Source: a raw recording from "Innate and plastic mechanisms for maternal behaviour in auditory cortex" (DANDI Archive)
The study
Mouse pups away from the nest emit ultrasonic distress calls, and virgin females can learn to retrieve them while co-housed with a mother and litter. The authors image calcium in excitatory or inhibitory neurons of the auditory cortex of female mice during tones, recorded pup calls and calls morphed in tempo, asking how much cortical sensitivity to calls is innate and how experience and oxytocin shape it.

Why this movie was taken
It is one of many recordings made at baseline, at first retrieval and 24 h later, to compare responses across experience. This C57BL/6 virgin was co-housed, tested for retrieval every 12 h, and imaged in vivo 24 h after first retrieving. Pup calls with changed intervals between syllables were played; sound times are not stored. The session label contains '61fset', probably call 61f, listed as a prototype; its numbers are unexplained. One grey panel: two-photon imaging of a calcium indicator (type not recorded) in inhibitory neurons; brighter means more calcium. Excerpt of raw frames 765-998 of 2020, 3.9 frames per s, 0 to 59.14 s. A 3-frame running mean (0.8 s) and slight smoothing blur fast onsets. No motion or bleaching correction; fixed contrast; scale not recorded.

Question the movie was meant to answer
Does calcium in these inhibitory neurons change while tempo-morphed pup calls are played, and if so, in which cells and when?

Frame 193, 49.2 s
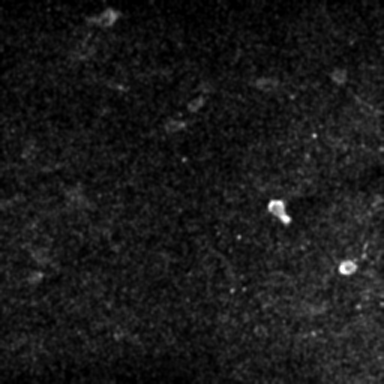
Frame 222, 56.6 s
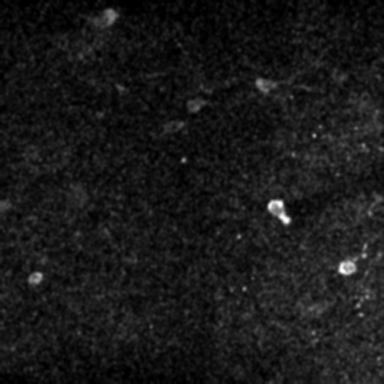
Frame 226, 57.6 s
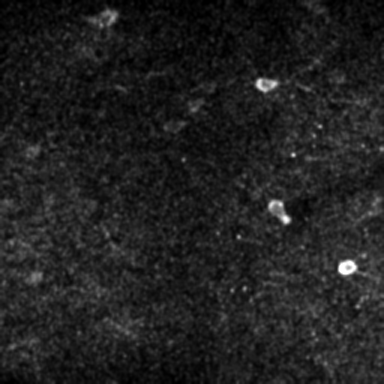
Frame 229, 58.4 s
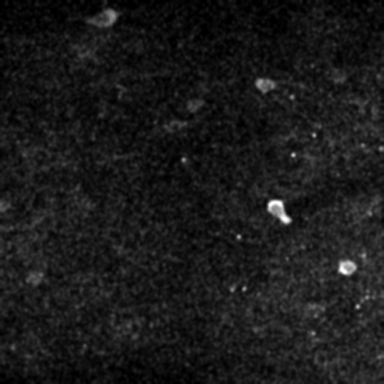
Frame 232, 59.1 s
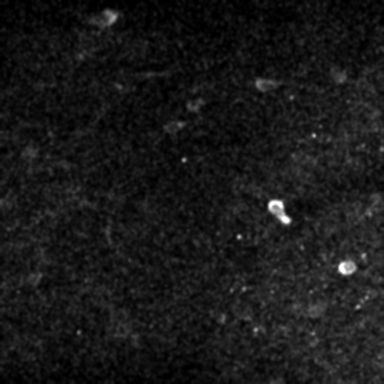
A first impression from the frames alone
Activity swaps between inhibitory neurons around 57 s, then swaps back. Frames: the extension cell is bright at 55.6 s and greyer at 57.3-57.6 s. Meanwhile the rounded cell has a very bright ring and the triangular soma flares. By 58.4 s the extension cell is bright again and the other two are falling. Outlines hold and nearby puncta persist, so a pure focus change would have to act in opposite directions on neighbouring cells. Knowledge: interneuron classes inhibit one another, for example VIP onto SST cells. Inference: mutual inhibition or a handover between differently tuned cells could do this. It is one exchange, and shared rises near 20 and 30.5 s argue against strict antagonism.

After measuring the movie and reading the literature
Neighbouring inhibitory cells briefly fell out of step
For about a second one bright inhibitory neuron dimmed while two others brightened, but all three had brightened together a second earlier and the dimming ended within that cell's usual range, so this clip gives no sign that the cells suppress one another.

Not testable first. Whether these cells inhibit one another needs paired recording or stimulation with cell-type staining, and whether sounds drive them needs sound times. Neither exists here. A depth stack, which would settle focus, is also missing.

What is seen. In one event near 57 s, the extension cell falls from 1294 to 814 units in a second and recovers. The rounded cell then reaches 2116 and the triangular cell 1528, about half a second after the trough. A second earlier, these three cells and a fourth had brightened together. The extension cell began to fade before the rounded cell's second climb, though the triangular cell was already rising. It ended inside its usual range, ninth deepest of 14 troughs. The fall was brisk, fifth largest of 228.

Does it recur? In 14 extension decays the rounded cell rose by over 200 units in one, and the triangular cell in one. Extension and rounded cells are positively correlated, with or without the event, and the rounded cell is below its mean at 11 of 14 extension troughs; no shuffle is as low. None of the five other movies has more opposite-going pairs than chance.

What speaks against this reading. At the six largest rounded peaks the extension cell falls on average, p = 0.05, inside the null without the index event. The triangular cell has only two events, so nothing is established for it. One strongly opposed pair in another movie slightly passes its null; much of that is slow drift. Five of ten puncta dim at 57 s, so a small focus change is not excluded, although the pattern does not match a true slip at 4.9 s.

Processing. The three-frame mean can smear onsets by about a frame each way, so sub-second order is approximate; it cannot invert one cell against another. Clipping lowers peaks. One optical plane is shown, without projection. The excerpt holds 234 of 2020 raw frames, so rarity is unknown.

Reading (about 80%). Neighbouring interneurons with their own transients and weak shared drive fell out of step once. The claim covers the extension and rounded cells in this clip; cause is inferred. Mutual inhibition is possible but unsupported.

Literature. The nearest opened paper, PMC9279161, already shows partly shared, cell-specific interneuron activity; nothing beyond one further example is new. PMC7591255 covers the suggested wiring. The source paper was not readable.

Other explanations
Handover, or differently timed sound responses of differently tuned cells: about 10%. For: 4 of 6 large rounded peaks come 0.8-2.3 s after an extension peak. Against: lag asymmetry p = 0.135; delays 0-5.4 s. Decisive test (sound times) cannot be run.
Mutual inhibition (for example VIP onto SST): about 4%. For: one exchange, and the borderline large-peak average (p = 0.05). Against: positive extension-rounded correlation, coinciding troughs, no dip below usual range, brightest-cell average of +0.38 sd at 84 events where injected dips gave -1.63. Weak or occasional inhibition hidden under shared drive is not excluded; paired recording or stimulation was not possible.
Axial focus shift: about 4%. For: 5 of 10 puncta dim at 57 s, the extension cell correlates weakly with mean puncta brightness (0.18 outside the slip), and a real slip occurs at 4.9 s. Against: change pattern correlates 0.02 with the slip; c197, c80 and c210, which mark the slip, do not move; extension shape correlation is 0.962-0.978 at the trough (frames 224-225), 0.893 in the slip. A slip in the other direction or plane is not excluded without a depth stack.
Processing: about 2%; see full report.

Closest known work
PMC9279161 (opened, passages), nearest: two-photon imaging of spontaneous activity in typed V1 interneurons; correlations are stronger within than across subclass, type and subtype. Same: partly shared, partly cell-specific interneuron activity. Differs: V1, typed cells, brain state measured. Nothing new is left beyond one example in auditory cortex during pup calls.
PMC7591255 (opened, passages): VIP and SST cells inhibit each other and have complementary contrast tuning. Same: the mechanism invoked. Differs: V1, typed cells, not one exchange.
PMC4460767 (opened, passages): A1 VIP responses lag PV by 10.6 ms. Same: heterogeneous auditory interneurons. Differs: milliseconds, anaesthetised; here 1-2 s.
PMC5030095 (not opened; abstract): locomotion raises VIP, SST and PV activity together during visual stimulation. Same: co-activation across classes. Differs: V1, locomotion measured.

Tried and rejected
Focus template, puncta and shape tests: focus unlikely, not excluded. Surround subtraction: not the cause. Average around triangular peaks: n = 2, uninformative. Brightest-cell average in 6 movies: -0.18 to +0.38 sd, 0 of 6 below the null, 2 of 6 (main, rec_15980832) slightly above it; injected 1.2 sd dips recovered in 6 of 6, so smaller dips could be missed. Large-peak average: post hoc, borderline. Opposite-pair counts: below null in 2 of 6 movies (main, rec_15980769), within in 4; automatic ROIs include dim non-somatic patches. Against: the most negative pair in rec_15980769 (r = -0.68, null limit -0.66) and in rec_15981073 (-0.69, at its limit of -0.69); in both, the two cells drift oppositely over time (r with time -0.61 and 0.71; 0.82 and -0.75), and r between four-frame changes is -0.39 and -0.12, so slow drift explains much, not all, of the first. Shuffles are circular shifts of autocorrelated traces, with no correction for multiple tests. The rest of the 2020 frames is unavailable.

